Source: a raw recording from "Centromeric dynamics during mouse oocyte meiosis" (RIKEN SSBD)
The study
The project holds confocal time-lapses of mouse oocytes in meiosis, on SUMO, PIAS ligases, Sgo2 and PP2A at centromeres, and on centromeric cohesion.

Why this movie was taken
It is one of four listed recordings of oocytes expressing mEGFP-PIAS1, a fusion of a SUMO ligase; four others carry PIAS1(dn), its dominant-negative C350S form. This one has the form not marked dn. It was not chosen for what it shows and may be uneventful. Left panel: fluorescence, maximum projection of 10 planes 2.7 µm apart, so depth is lost; green is mEGFP-PIAS1, magenta is H2B-mCherry (chromosomes). Right panel: transmitted light, middle plane only. Field 30 µm, 0.094 µm per pixel. 105 frames, about 9.46 min apart, 0 to 983.4 min; the stage at the first frame is not recorded, and no treatment is stated. Images are smoothed, gamma 0.8, with fixed contrast per channel for this movie, so weak signal may be mostly background. Bleaching is uncorrected. Whole-field jumps are probably re-centring by the microscope. Two frames are missing and black.
Question the movie was meant to answer (inferred): where is mEGFP-PIAS1 relative to the chromosomes, and does this change over time?

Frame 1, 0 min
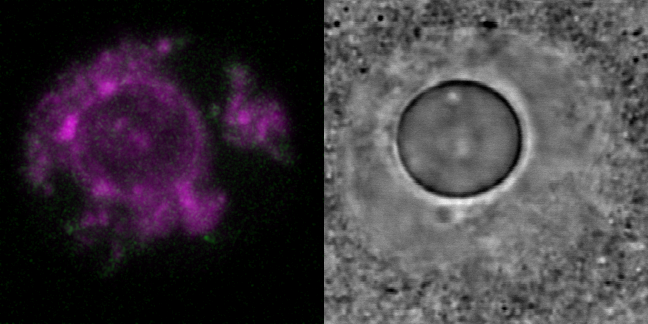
This is a fully grown mouse oocyte still held in prophase I, with its germinal vesicle (the large nucleus) intact. A smooth nucleoplasm, about 24 µm across, sits within granular cytoplasm and holds one dense, round nucleolus of about 11 µm. H2B-mCherry shows chromatin wrapped around this nucleolus as a rim, with brighter clumps on and beside it and a separate patch further out in the nucleoplasm. The rim resembles the "surrounded nucleolus" state, which in other work marks transcriptionally quiet oocytes that are competent to mature. The clumps are probably pericentromeric heterochromatin, but no centromere marker confirms this.

When such an oocyte resumes meiosis, CDK1 activity rises, the nuclear envelope breaks down, chromosomes condense into bivalents and a spindle assembles over several hours. At anaphase I, separase cleaves arm cohesin, while Sgo2 and PP2A protect the centromeric cohesin that holds sister chromatids together until meiosis II. PIAS1 promotes the attachment of SUMO to target proteins, so its location could indicate where SUMO signalling acts on chromosomes.

mEGFP-PIAS1 is weak but already sits on the chromatin: its signal traces the rim, the clumps and the outlying patch, several-fold above the chromatin-free nucleoplasm, with almost none in the cytoplasm. A few small brighter foci lie at or just off chromatin edges. The nucleus therefore imports PIAS1 and chromatin retains it, mostly diffusely rather than at clear centromeric spots.

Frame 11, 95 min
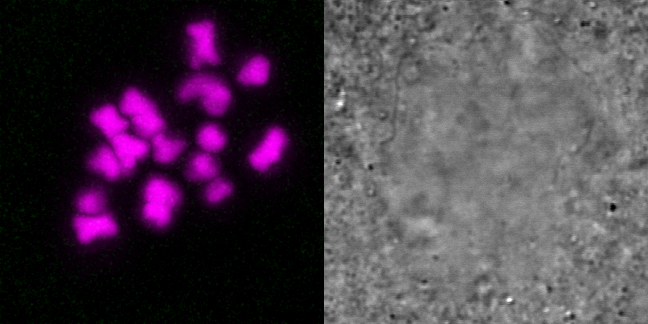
The oocyte has resumed meiosis and is now in early prometaphase I. Through 19 min the germinal vesicle persists. By 28 min the chromatin has condensed into threads and the nucleolus has shrunk from about 11 to 8.5 µm, although the nuclear outline is still visible; by 38 min the nucleolus is gone and the outline has collapsed. Chromatin-bound mEGFP-PIAS1, clear to 19 min, has already dropped to the detection floor at 28 min, so the envelope probably began to leak between 19 and 28 min and was dismantled by 38 min. Dilution into the much larger cytoplasm would explain the loss, and mitotic-type phosphorylation might also release PIAS1 from condensing chromatin. Rising CDK1 activity would drive all of this and also disperses nucleoli. H2B brightens mainly because the chromatin compacts.

The chromosomes first gather where the nucleolus was, then between 66 and 95 min separate into short, thick bodies, some with bivalent-like lobes. About 15 are distinguishable of the 20 bivalents expected, the rest probably overlapping. In other work, growing microtubules drive this spreading; no spindle marker shows it here. Thin wrinkled lines around the organelle-poor zone may be envelope remnants.

No centromeric foci are visible.

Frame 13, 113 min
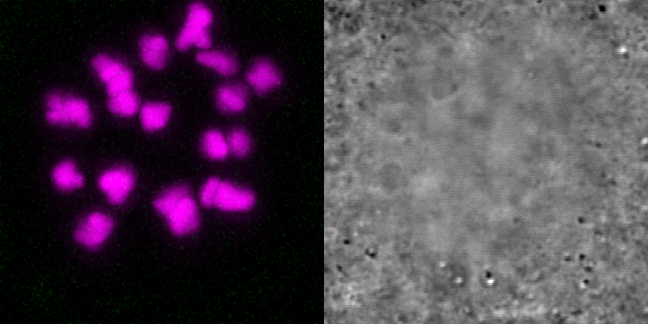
The bivalents are spreading outward in prometaphase I, from an uneven scatter toward a loose ring around a chromosome-poor centre about 7 µm across. The tight group of about five bodies on one side at 95 min stretches into an arc by 104 min and breaks up further by 113 min. Roughly 17 bodies can now be told apart, although some still touch or overlap in projection. Neighbours change their relative positions, so this is real rearrangement rather than only a field shift.

In other mouse oocytes, microtubules form a ball after envelope breakdown, and chromosomes move to its surface before collecting into an equatorial belt. The empty centre probably reflects that ball, but microtubules are unlabelled, and a projection cannot separate a ring from a shell.

The wrinkled lines are no longer distinct from 104 min, which fits envelope remnants dispersing or leaving the imaged plane. mEGFP-PIAS1 remains at background, with no detectable chromosomal or centromeric enrichment during this spreading.

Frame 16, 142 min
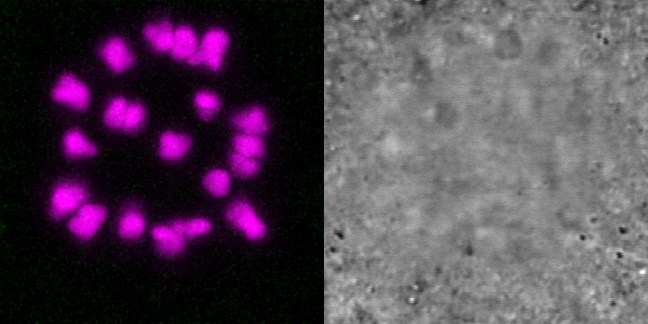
The bivalents are still in prometaphase I, and now redistribute toward a rim rather than spreading further. The set stays about 20 to 23 µm across, but bodies that were clumped on the lower side at 113 min line up along that edge by 132 min, while others form a chain on one flank. About 19 bodies can be told apart, close to the 20 bivalents expected.

Several bodies remain inside the rim, including one near the middle throughout. They may lie on the upper or lower face of a shell, which would suit chromosomes carried on the surface of a microtubule ball, but depth is lost. One inner body changes from a single oval to two lobes by 142 min, perhaps a bivalent turning or two overlapping ones separating; anaphase is unlikely, as no coordinated separation occurs.

No equatorial belt or bipolar axis is evident yet, about 110 min after envelope breakdown. mEGFP-PIAS1 just begins to lift off the detection floor as an even cytoplasmic haze, with no reliable excess on chromosomes.

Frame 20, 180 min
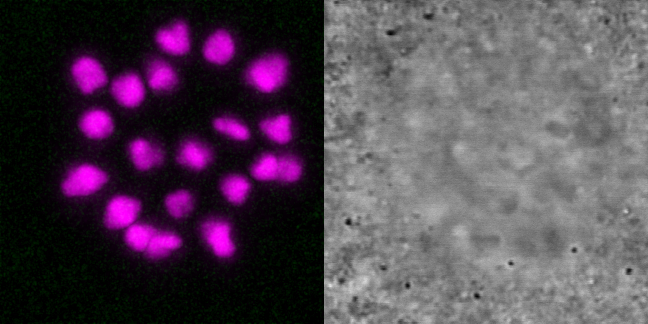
The bivalents remain in prometaphase I and move individually across the microtubule-ball region (inferred), filling the chromosome-poor interior rather than completing a rim. One leaves the flank and ends about 4.5 µm from the central bivalent, half its earlier distance, while another detaches from the lower cluster and also moves inward. Their neighbours hold back or move outward, so simple rotation of the whole set is unlikely.

The two-lobed inner body was two overlapping bivalents: its lobes round up, still touching, by 161 to 170 min and lie over 4 µm apart by 180 min. About 20 bodies are now countable, matching the full set, with no sign of anaphase.

The span stays near 22 µm, which suggests spacing out at constant overall size. Kinetochore-microtubule attachments and pushing on chromosome arms could drive this, but neither is labelled. The inward moves weaken the earlier rim trend, and no belt has formed. The cytoplasmic mEGFP-PIAS1 haze keeps rising slowly, as expected if new protein is still being made, without foci on the chromosomes.

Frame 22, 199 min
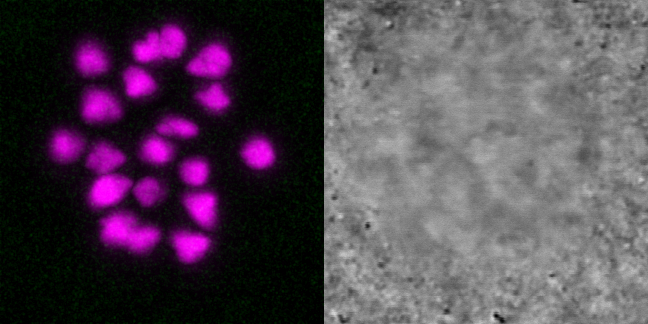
The bivalents are drawing in from the flanks, so the set is becoming an elongated cluster, perhaps the first step toward an equatorial belt. Measured between the outermost bivalent centres, the width falls from about 19 to 16.5 µm by 189 min; at 199 min all but one bivalent lie within about 14 µm. The length holds near 19 µm, so this is not uniform shrinkage. The exception moves away from its neighbours after 189 min, ending about 6 µm from the nearest.

A microtubule ball elongating into a bipolar spindle could gather chromosomes this way, leaving one bivalent temporarily off the belt. A disc or shell turning in projection would look similar, however, and no spindle axis is visible. Several bivalents now look tapered, possibly under kinetochore pull.

About 19 bodies are countable, with overlap probably hiding one. mEGFP-PIAS1 remains a slowly rising cytoplasmic haze, without centromeric foci.

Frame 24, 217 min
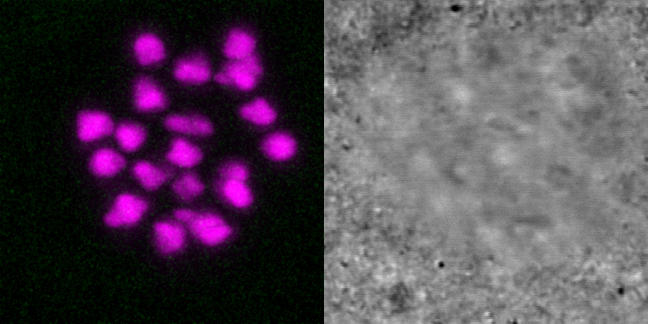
The bivalents are still exchanging neighbours in prometaphase I, about three hours after envelope breakdown, rather than settling into a belt. The isolated bivalent is no longer so separate: its nearest gap stays near 6 µm to 208 min, then closes to about 4 µm by 217 min, mostly because a neighbour moves outward. Elsewhere, one bivalent leaves its touching partner and crosses about 3.5 µm to another.

The 199 min narrowing has not continued. Without the isolated bivalent, the set widens from about 14 to 15 µm while its length falls from 19 to 18 µm, so my suggested first step toward a belt looks premature.

One central bivalent lengthens from about 3.8 to 4.5 µm and looks two-part, perhaps through opposing kinetochore pull, or by turning into view. The isolated bivalent is two-lobed at 208 min but round again at 217 min, which suggests tumbling or passing overlap, not homolog separation. The mEGFP-PIAS1 haze is brighter than at 199 min but stays diffuse.

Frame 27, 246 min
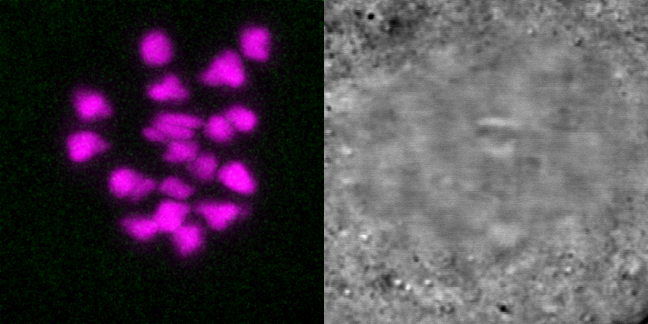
The bivalents now give the first hint of a shared spindle axis, still in prometaphase I. The long central bivalent stays narrow, stretching from about 4.5 to 5.3 µm at 236 min. A second, stretched on one flank at 236 min, is probably the one that by 246 min lies against it, long axis parallel, after closing a gap of about 6 µm. Thin transmitted-light lines coincide with this pair, placing it near the middle plane. Opposing kinetochore pull could align them this way, although no microtubules are labelled.

Their axis runs across the long dimension of the set, as expected if a belt were forming between poles on the flanks. Centre-to-centre width rises from about 17 to 21 µm, then drops to 16 µm as flank bivalents move inward, while length holds near 18 µm. Narrowing reversed before, and many bivalents remain scattered. The formerly isolated bivalent and its neighbour now touch. No homologs separate. mEGFP-PIAS1 continues to build up in the cytoplasm, with at most a trace over the chromosomes.

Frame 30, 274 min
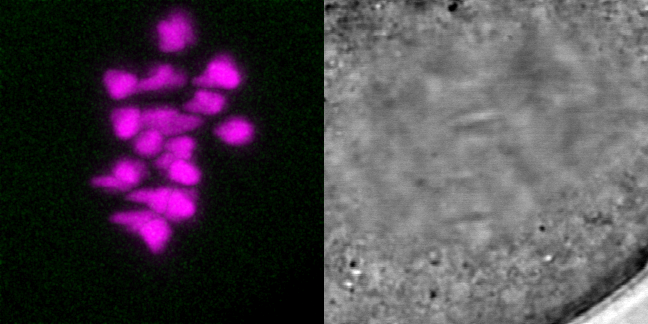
The bivalents are now collecting into a rough equatorial belt, still in prometaphase I, so the axis suggested at 246 min is strengthened. Width between outermost bivalent centres stays near 16 µm to 255 min, falls to 14.5 µm at 265 min and about 11 µm at 274 min, while length holds at 18 to 19 µm. Flank bivalents move inward, and the two at one end converge until they probably overlap. One bivalent remains off to one side.

Several bivalents are elongated across the belt, some with tapered ends, and transmitted-light lines now also mark one near its lower end. Opposing kinetochore pull on a more bipolar spindle would explain this shared orientation, though microtubules are unlabelled. The central stretched pair probably slides nearly end to end by 265 min, then overlaps again, so alignment is not yet stable.

The centre of the set comes from about 19 to 17 µm of the nearest cell edge, perhaps the start of spindle migration. No homologs separate. mEGFP-PIAS1 haze still rises, and a very faint diffuse coat over the bivalents begins to stand out from it.

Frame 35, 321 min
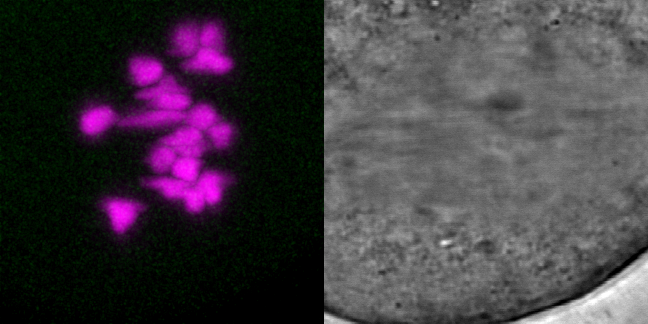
The oocyte remains in prometaphase I, nearly 5 h after envelope breakdown, and is still congressing its bivalents onto a belt that is not yet stable. Two flank bivalents lie apart at 293 min; one rejoins the main group by 303 min and the other reaches the upper end by 312 min. Overall width rises from about 11 to 15 µm, drops to 9 µm at 312 min, then returns to about 12 µm as a bivalent on the opposite flank moves outward. A lower one also stays off the belt.

These exchanges suggest kinetochore attachments are still being corrected, though that is inferred. Stretched bivalents keep a common axis, and faint transmitted-light streaks running the same way now extend beyond the chromosomes, perhaps spindle microtubule bundles. The uppermost body resolves into two lobes, supporting the overlap suspected at 274 min rather than homolog separation. The set now lies about 15.5 µm from the nearest cortex, slightly closer again.

mEGFP-PIAS1 is faint but diffusely enriched over the bivalents, about 1.5 times the haze around them, with no foci.

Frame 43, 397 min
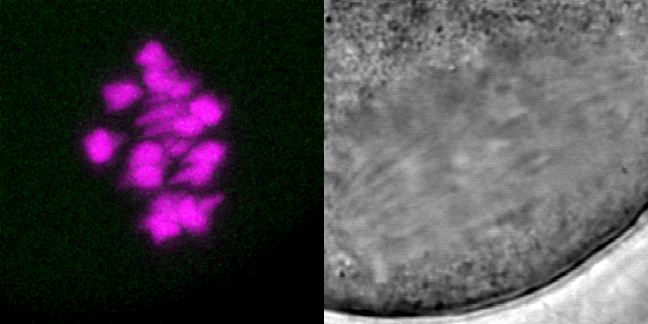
The oocyte is still in prometaphase I, about 6 h after envelope breakdown, with most bivalents now held on a more persistent belt and one repeatedly failing to stay on it. The lower straggler rejoins by about 350 to 359 min, and a bivalent off the opposite flank at 350 min is back in the group by 359 min. The remaining flank bivalent, probably the same one throughout, comes from about 9 to 10 µm off the belt midline at 331 min to the belt's edge by 340 to 350 min, then is out again at about 8 µm by 378 min and 6.5 µm at 397 min.

At 369 min the belt is tightest, about 6 µm wide without this straggler, with bivalents stretched in parallel. By 397 min gaps reopen and another bivalent edges outward, so this is not a stable metaphase plate.

Stretched bivalents and transmitted-light streaks tilt together, strengthening the case that the streaks are spindle fibres. The set's distance to the nearest cortex falls from about 15.5 to 12.5 µm, which fits migration of the whole spindle toward the cortex before anaphase (PMC6168559). No homologs separate. The mEGFP-PIAS1 haze and the diffuse coat on the bivalents both brighten.

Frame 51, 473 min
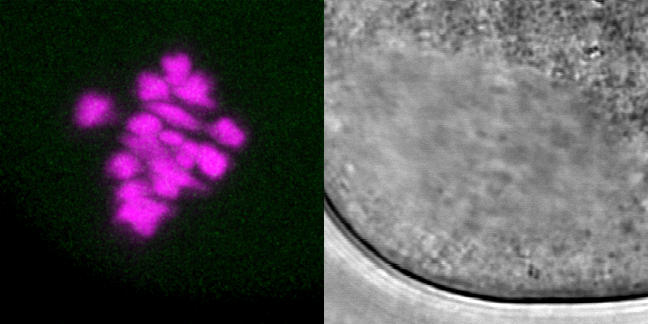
The oocyte remains in prometaphase I, about 7 h after envelope breakdown, holding most bivalents on a belt but failing to keep in what is probably the same flank straggler. This bivalent reaches the edge of the group at 416 min, about 4 µm off the midline, then is out again at about 8 µm by 426 min and stays roughly 7 to 9 µm off to 473 min. At 426 and 435 min its belt-facing side tapers into a thin tip, perhaps an arm or kinetochore pulled toward the far pole. Without it, the belt narrows from about 9 µm at 426 min to 6 µm at 444 min, then returns to 9 µm by 473 min as bivalents on both flanks edge outward.

The stretched bivalents and fibre-like streaks turn about 40°, and the cortex turns the same way by a similar amount. This favours rotation of the whole oocyte over spindle rocking. The inferred spindle stays roughly parallel to the cortex, 12 to 14 µm away, with no further approach. No homologs separate.

mEGFP-PIAS1 is now plainly on the chromosomes as a diffuse coat, including the straggler, about 1.65 times the surrounding cytoplasm, but without distinct foci. The haze itself keeps rising and ends at the oocyte's edge, so it is accumulating protein rather than constant autofluorescence.

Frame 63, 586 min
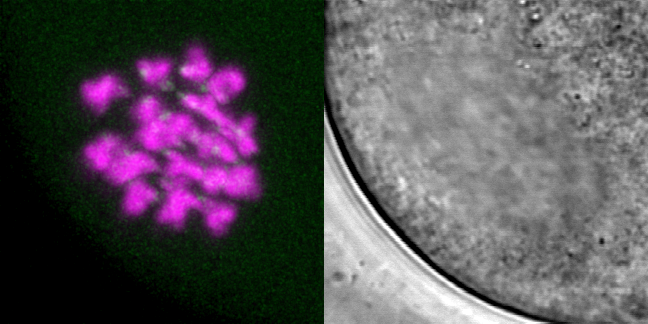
MEGFP-PIAS1 now gathers into discrete foci in late prometaphase I, about 9 h after envelope breakdown, on top of the diffuse chromosomal coat. A few specks at 567 min become about 15 bright foci by 577 min and more than 20 by 586 min. Many sit at bivalent edges or tips, others over chromosome bodies or in the gaps. Mouse centromeres lie at chromosome ends, so some foci may be centromeric, but no marker confirms it. From 548 to 586 min the signal over chromosomes rises by about a third while the cytoplasmic haze rises by only about 6%, so PIAS1 is being recruited locally rather than merely following its slow accumulation.

Meanwhile, the bivalents lose their belt. It persists as an oblique band about 7 to 8 µm wide at 511 min, then opens by 548 min into a rounded array about 16 to 18 µm across. The fibre-like streaks also fade, so the spindle may have tilted out of plane, turning the plate partly face-on, or alignment may have failed. Several bivalents remain stretched in parallel, so a purely end-on view is unlikely. No two separating homolog sets are visible, so I would not call anaphase I.

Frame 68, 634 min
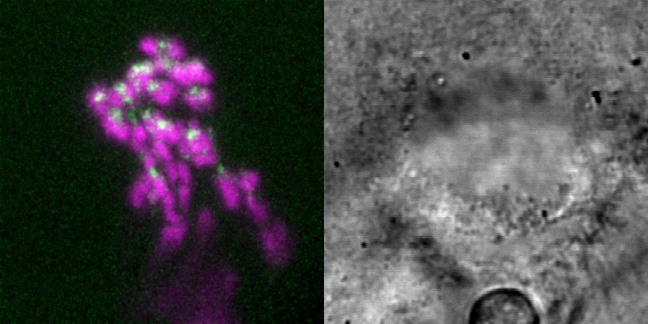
The oocyte has probably entered anaphase I between 605 and 615 min, about 9.5 h after envelope breakdown. Through 605 min the bivalents remain thick and compact in their rounded array. By 615 min they are thinner, more numerous bodies in parallel rows, and the set lengthens from about 17 to 23 µm by 624 min. By 634 min, small bodies, probably dyads, group at one end, while thin strands trail toward a blurred H2B mass, perhaps the partner set leaving the imaged depth. Separase cleaving arm cohesin would allow this; the strands could be lagging or entangled chromosomes. Two clean sets are not resolved, and no polar body is identifiable. The parallel separation favours a tilted plate over failed alignment at 586 min.

mEGFP-PIAS1 foci rise gradually to 605 min, then brighten and multiply, many at or just beyond chromosome tips, fitting centromeres or kinetochores leading poleward. The chromosomes also look sharper, so changed focal depth may contribute. Foci are still present at 634 min, mostly on the compact group.

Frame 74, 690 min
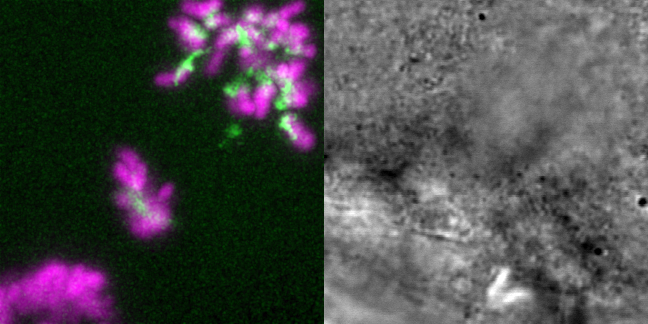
The oocyte is completing a disordered anaphase I, and late-separating chromosomes stay strung between the two sets. From 643 min mEGFP-PIAS1 also gathers in a smooth, H2B-poor cup between the lagging chromosomes. The cup brightens and narrows through 671 min and is a thin arc at the laggards' centre by 690 min. Its position between the sets, its even texture and its compaction fit the spindle midzone becoming a midbody, though microtubules are unlabelled; if so, the laggards are caught at the division plane.

The compact set draws together by 652 min, but H2B-poor PIAS1 threads, some about 5 µm long, link it toward the lagging cluster by 662 to 671 min. They may be midzone fibres or stretched chromatin or centromeric material under tension. By 681 min one rod with a PIAS1-rich tip lies between the groups, and by 690 min no thread spans the gap. The lagging cluster remains about 15 µm from the main set. A larger H2B mass beyond it is probably the partner set, perhaps in a forming polar body, and it carries almost no PIAS1.

PIAS1 foci line the poleward face to 671 min, fitting leading centromeres. By 690 min the main set loosens into separate, probably dyad, bodies carrying larger PIAS1 patches, perhaps entering meiosis II.

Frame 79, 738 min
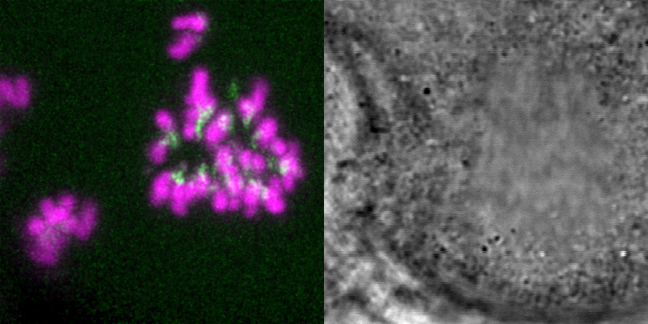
The oocyte is probably passing from anaphase I into early meiosis II, with the main set reorganising around a new spindle. Its separate bodies, probably dyads, spread by 709 min, ring an almost chromosome-free centre at 719 to 728 min, then partly refill it by 738 min, when a pair of rods lies apart on another side. A rounded organelle-poor zone about 14 µm across, faintly streaked, now coincides with them, consistent with meiosis II spindle assembly, though microtubules are unlabelled.

mEGFP-PIAS1 patches are largest at 700 to 709 min, including beads linking an outlying rod to the set. Many then lie at chromosome ends facing the centre, fitting telocentric centromeres, before weakening by 738 min. Neither H2B nor the cytoplasmic PIAS1 haze dims with them, favouring PIAS1 release over focus loss or bleaching.

The laggards stay compact about 12 to 17 µm away with only a fading central PIAS1 patch, apparently inside the oocyte's cytoplasm; rods briefly bridge the gap at 728 min. The partner mass breaks into separate, well-resolved bodies beside a curved membrane, supporting but not proving a polar body. It shows no PIAS1 above the haze while the retained set is at its peak, so enrichment is confined to chromosomes in the oocyte. Retained laggards would risk aneuploidy.

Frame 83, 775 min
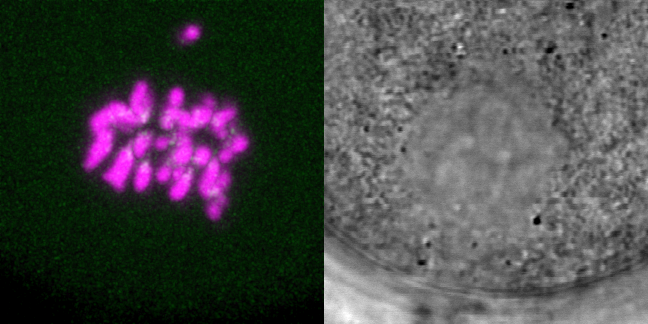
The oocyte appears to be in early meiosis II, with its main chromosome set still in a prometaphase-like array around a probable new spindle. Bodies that are probably dyads form loose rows, many with arms pointing outward and the last PIAS1 foci inward, as expected if telocentric centromeres face a central microtubule mass. The organelle-poor zone stays coincident with them, about 14 µm across, and is more clearly rounded by 775 min, but no metaphase plate has formed.

One rod lies apart on the laggard-facing side at 747 min, its PIAS1-marked tip toward the set. It joins by 766 to 775 min, so kinetochore-led capture is likely, though its origin is unclear. The outlying pair on another side stays unattached. It resolves into two parallel rods at 766 min, perhaps sister chromatids.

mEGFP-PIAS1 over the chromosomes keeps weakening, by about a third from 747 to 775 min, while H2B stays strong and the cytoplasmic haze brightens slightly; one H2B-poor streak shrinks and is gone by 775 min. Bleaching would dim the haze too, so PIAS1 is probably leaving the chromosomes. The laggards and partner mass leave the field, so their fate is unknown.

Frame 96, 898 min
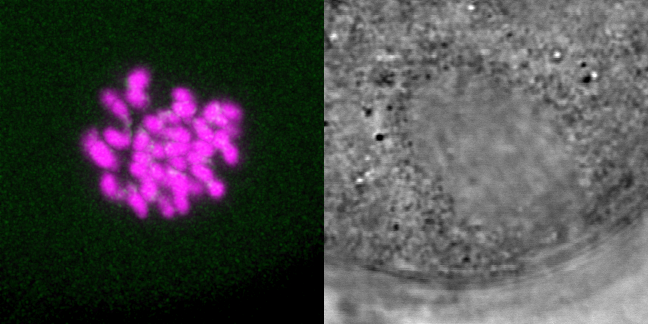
The oocyte stays in a prometaphase-like early meiosis II, nearly 5 h after anaphase I onset, with no lasting metaphase plate. The main set keeps changing its internal arrangement but remains about 15 µm across. At 879 min many bodies lie parallel along an oblique axis, but by 898 min they are jumbled again, with a crowded middle and several bodies splayed outward.

The organelle-poor zone changes from rounded to a tilted oblong by 860 to 898 min, its faint streaks roughly parallel to that shared axis. Elongation of a microtubule ball toward bipolarity would explain this. The cortex shifts by only a few degrees meanwhile, so a turn of the whole oocyte in the image plane contributes little.

The outlying pair comes from about 6 to 3 µm of the set between 794 and 813 min and is no longer separate by 832 min, so it was probably captured, although loss from the imaged depth is possible. About 25 bodies or lobes are visible, too ambiguous to tell dyads from single sisters.

mEGFP-PIAS1 stops falling at about 804 min and holds a steady low level at chromosome tips, in gaps and on one thin strand, so its release is incomplete.

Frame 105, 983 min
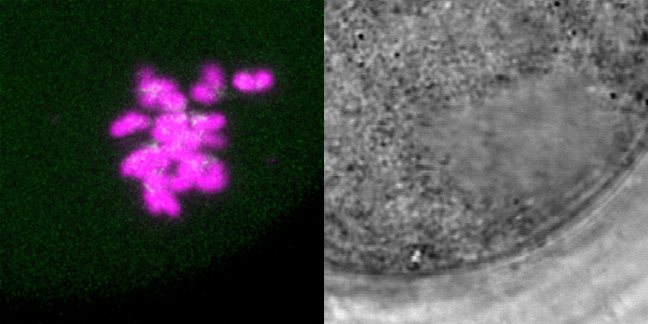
The dyads (probable identity) are gathering into a rough belt in late prometaphase II, though no tight metaphase II plate has formed by the end. The main set narrows from about 15 to 11 or 12 µm by the end, while its length stays around 14 µm. The organelle-poor zone is now an oblong lying across this belt, and several flank chromosomes point along its long axis, as expected if a bipolar spindle pulls on their kinetochores. The zone's axis turns by roughly 50 to 60° from 908 to 983 min, against about 10° for the visible cortex, so the spindle itself probably rotated.

Alignment remains incomplete. A body that has drifted off one flank by 908 min, and lies furthest out at 917 to 927 min, probably rejoins by 946 min, while a two-lobed body stays off the opposite side from 955 min, perhaps a dyad with its two sisters resolved. No sister sets separate.

mEGFP-PIAS1 partly recovers on the chromosomes, its excess over a flat cytoplasmic haze rising by about 40% from 898 to 983 min as patches at chromosome tips and in gaps. This could be renewed recruitment, though tighter packing in projection may add to it. The level stays well below the peak reached between anaphase I and early meiosis II.

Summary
This oocyte matured from prophase I into meiosis II, with a disordered first division. Its germinal vesicle probably began to leak at 19 to 28 min and had collapsed by 38 min, presumably as CDK1 activity rose. The chromatin condensed into bivalents that spread and exchanged neighbours, probably on a microtubule ball (spindle not labelled), then collected from about 246 to 274 min into a belt as opposing kinetochore pull stretched some along a shared axis. The set moved from about 20 to 12.5 µm of the cortex between 236 and 397 min, fitting spindle migration. The belt never became stable: a flank bivalent repeatedly came off it, and by 548 min the set opened out, possibly because the spindle tilted. Anaphase I probably began at 605 to 615 min, when thinner bodies moved apart, as expected once separase cleaves arm cohesin. Laggards still lay between the two sets at 690 min. From about 700 min the main set, probably dyads, reorganised around a new organelle-poor zone, and by 983 min it formed a rough belt without a tight metaphase II plate.

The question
MEGFP-PIAS1 clearly moves relative to the chromosomes, but centromeric identity is unproven. It sits on germinal-vesicle chromatin at 0 to 19 min and is lost by 28 min. From about 140 min it accumulates as a cytoplasmic haze, and from about 274 to 322 min as a faint diffuse coat on the bivalents that strengthens to 1.65 times its surroundings by 473 min. Foci appear at 567 to 577 min, brighten to 634 min, and become large patches by 690 to 709 min. Many lie at chromosome tips, where mouse centromeres sit, but others lie over bodies, in gaps or on strands. They weaken to about 804 min, then recover slightly by 983 min. Steady haze argues against bleaching. In one C350S oocyte, condensed chromosomes show no enrichment despite a rising haze, so the coat is not bleed-through and may need ligase activity. Projection and the missing centromere marker limit the answer.

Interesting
1. PIAS1 fills an H2B-poor cup among the laggards (643 to 690 min), probably the spindle midzone; two other PIAS1 oocytes show a chromosome-free patch between separating sets. Threads toward the main set (662 to 671 min) may be midzone fibres or entangled DNA: the related PIASy modifies topoisomerase II in frog egg extracts and is needed for decatenation at human centromeres (PMC1762334). Confidence is moderate for the midzone, low for the threads. Test with tubulin, DNA, PICH and centromere labels.

2. The partner set, probably in a polar body, carries no PIAS1 above haze when the retained set peaks (700 to 728 min). In another oocyte both sets start alike, then only the retained one gains foci. The oocyte's cytoplasm may supply or license recruitment. Confidence is moderate. Test with photobleaching and endogenous PIAS1 staining.

3. Foci appear about 30 to 50 min before visible anaphase here, but only after anaphase began in two other oocytes, and in one that never divided only a diffuse coat formed. A late cell-cycle change may trigger them, with homolog separation delayed in this cell. Confidence is moderate for timing, low for cause. Test by holding metaphase I with proteasome inhibition, and compare lagging in H2B-only and C350S oocytes.

